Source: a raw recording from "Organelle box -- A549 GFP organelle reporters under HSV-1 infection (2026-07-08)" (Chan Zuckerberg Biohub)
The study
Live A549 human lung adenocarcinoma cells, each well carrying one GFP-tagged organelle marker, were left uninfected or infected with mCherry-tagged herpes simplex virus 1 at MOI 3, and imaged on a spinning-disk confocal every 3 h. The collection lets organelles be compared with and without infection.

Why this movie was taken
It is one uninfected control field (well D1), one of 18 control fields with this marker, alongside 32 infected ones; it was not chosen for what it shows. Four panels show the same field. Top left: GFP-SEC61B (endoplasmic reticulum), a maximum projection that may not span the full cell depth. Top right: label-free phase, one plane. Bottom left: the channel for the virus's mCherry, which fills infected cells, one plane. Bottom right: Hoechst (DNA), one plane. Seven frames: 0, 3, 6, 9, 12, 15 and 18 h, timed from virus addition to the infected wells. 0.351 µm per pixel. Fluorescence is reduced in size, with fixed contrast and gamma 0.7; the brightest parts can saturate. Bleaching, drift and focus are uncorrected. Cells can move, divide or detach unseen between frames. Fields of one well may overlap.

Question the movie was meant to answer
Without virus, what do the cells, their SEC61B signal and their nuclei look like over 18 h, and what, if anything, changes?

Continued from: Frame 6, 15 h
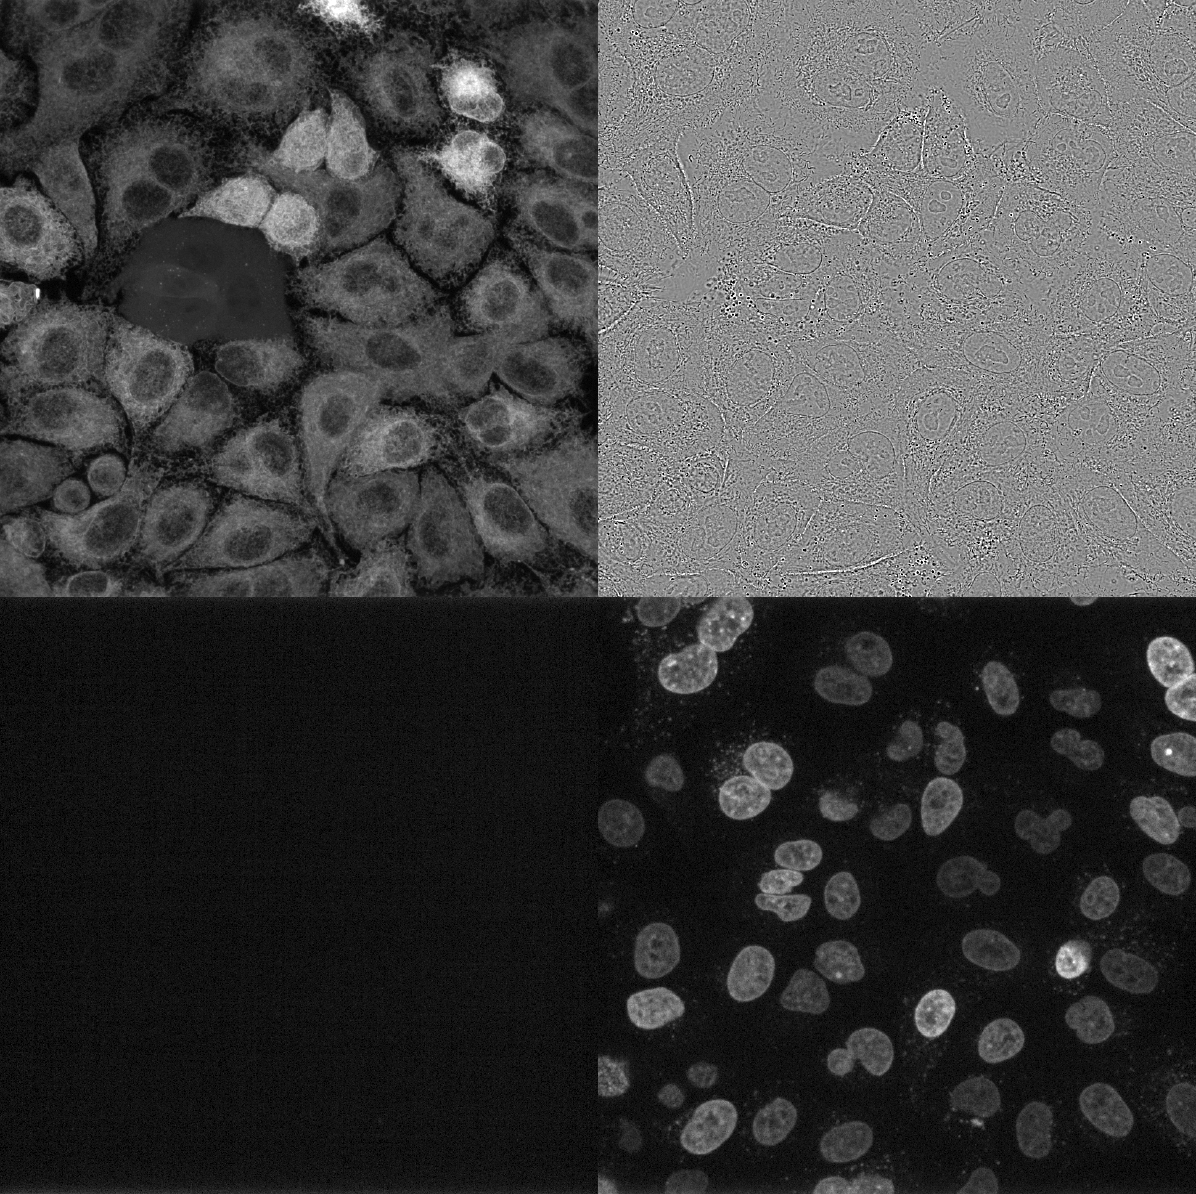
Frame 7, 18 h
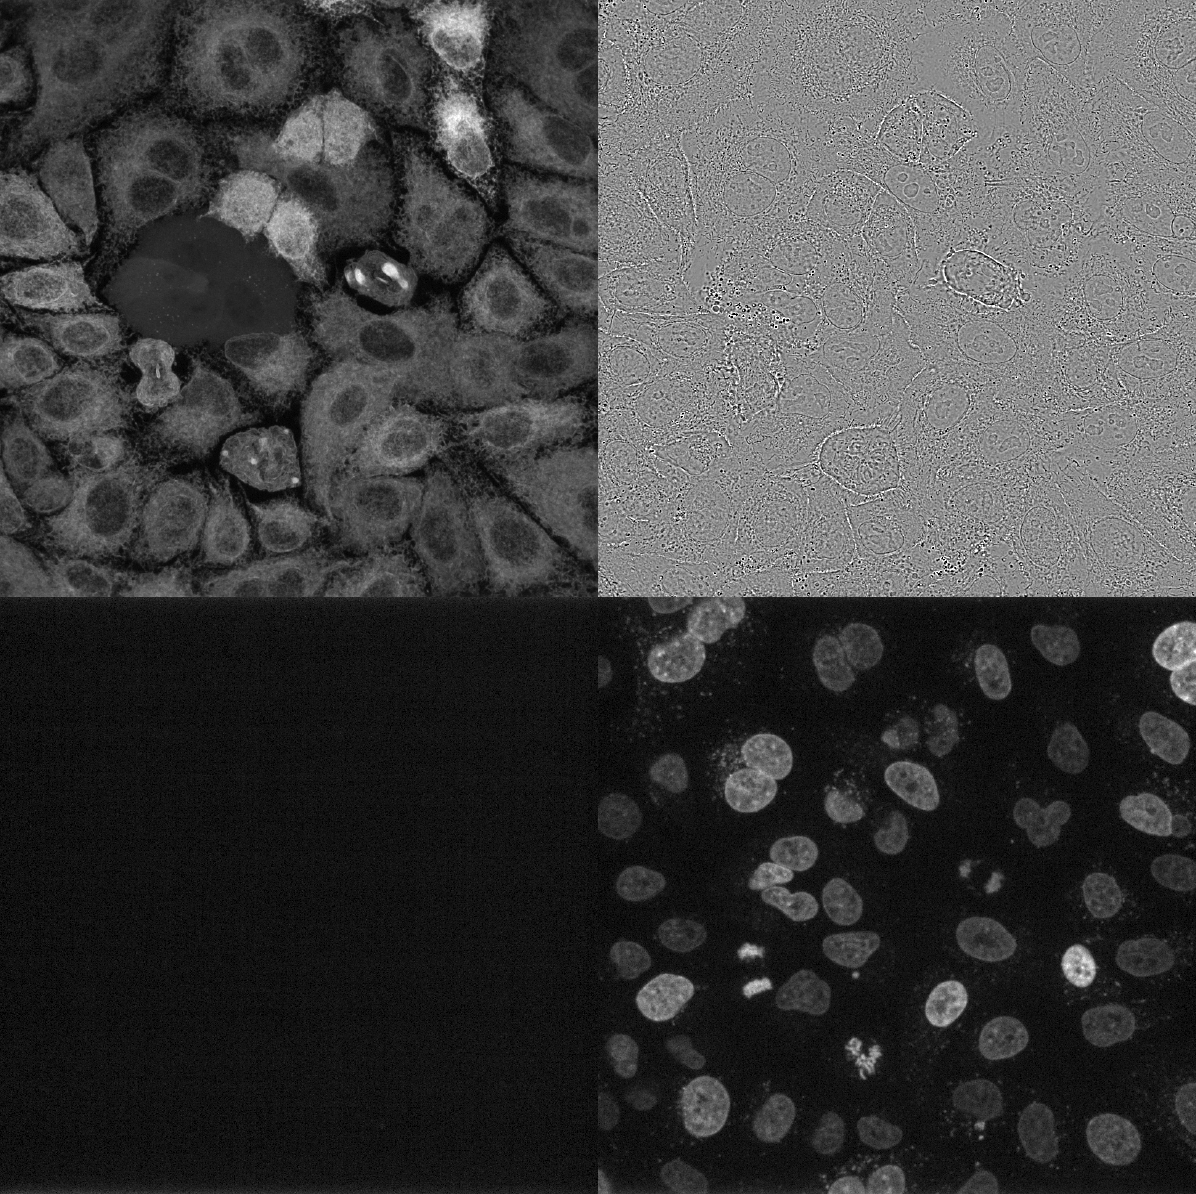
Three cells are caught in mitosis at once, showing stages the 3 h interval usually hides. One below the dim group is in late anaphase or telophase: its furrow pinches between two chromatin plates. Another, to the right of that group, has separated chromatin masses with dense SEC61B patches beside them. Both have a SEC61B bar about 4 µm long between the masses, lying along the division axis, probably ER membrane bundled in the spindle midzone. The second cell shows no furrow yet, so a furrow need not have made its bar. Its masses look unequal in this one plane, and faint scraps of DNA lie between them, possibly lagging chromatin. The third, lower down, is probably in prometaphase, with scattered condensed chromosomes, ER foci and no rim. The last two had nuclei with a satellite or bud at 15 h, so this abnormality did not stop mitotic entry.

At the left edge below the former large gap, and near the bottom, compact pairs with nuclear rims replace single cells, suggesting two more unseen divisions. The brightest daughters spread and their nuclei smooth, supporting recent reassembly.

mCherry stays empty. Over 18 h, the main ER changes were tied to division and spreading. Most daughters I could follow rebuilt a rim and network, but the two bright-ER pairs born by 12 h are still compact, with the layout partly hidden.

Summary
A549 cells form a spreading, dividing epithelial sheet, and their ER is remodelled as they do so. In interphase, SEC61B marks a dense perinuclear ER continuous with the nuclear envelope and a looser peripheral network. Bordering cells flatten and crawl into free space throughout: the large gap loses about 40% of its area in the first 3 h and is a slit by 9 h, and both main gaps are essentially closed by 15 h.

Mitosis is first caught at 6 h, as one probable prometaphase, and last at 18 h, when three cells are in it at once. New pairs from 6 h onward imply further divisions between frames. Mitotic cells pull in and lose the SEC61B rim, and most gather ER into patches; near metaphase these lie outside a dark chromosome zone. The cells caught at 6 and 12 h had become daughters with rims and networks by the next frame, so exit and ER rebuilding fit within 3 h. The brightest cell's two daughters both stay bright, so ER is shared. I saw no clear death.

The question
Partly answered. Without virus, the sheet spreads, closes its gaps and divides; interphase ER keeps its rim and network, most nuclei stay smooth ovals, and lobed or satellite nuclei are present from the start. The mCherry channel stays empty throughout. Frames 0, 9 and 15 h show gap closure; 6 to 9 h and 12 to 15 h show ER loss and recovery around mitosis; 18 h shows three mitotic stages.

Interphase architecture returned in most daughters, but some bright ones never show it clearly. Mean SEC61B signal over cell-covered area falls by about 17% and Hoechst in nuclei by about 30%. Three other control fields lose 17 to 22% of SEC61B, so this is not peculiar to this field, but bleaching, spreading and dilution cannot be separated. One field cannot give rates.

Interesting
1. Two dividing cells at 18 h have a SEC61B bar about 4 µm long between their chromatin masses, along the division axis. It could be ER bundled in the spindle midzone, or membrane gathered by the furrow; one cell has no visible furrow, which favours the midzone. The bar is clear, its identity uncertain. Minute-scale z-stacks with tubulin and plasma-membrane markers would tell.

2. A nucleus with a satellite body persists from 0 to 15 h, then its cell enters probable prometaphase at 18 h; a budded nucleus also divides, with faint DNA scraps between its masses. In HeLa cells, micronucleated cells also enter mitosis, and their daughters may have no micronuclei or more of them (PMC2851613). I am fairly sure of entry, not of satellite fate or of lagging chromatin. Tracking H2B and lamin through mitosis would test this.

3. Two bright-ER pairs born by 12 h remain compact at 18 h with blurred nuclei, while other daughters spread within 3 h. Each pair still covers about 500 to 600 µm², close to what its mother covered at 9 h. High SEC61B might slow respreading, or crowding might hold them above neighbours, as perhaps it already held the mothers. I am moderately sure of the delay; two pairs cannot show cause. Full-depth imaging and comparing spreading time with SEC61B level and local density across control fields would separate these.

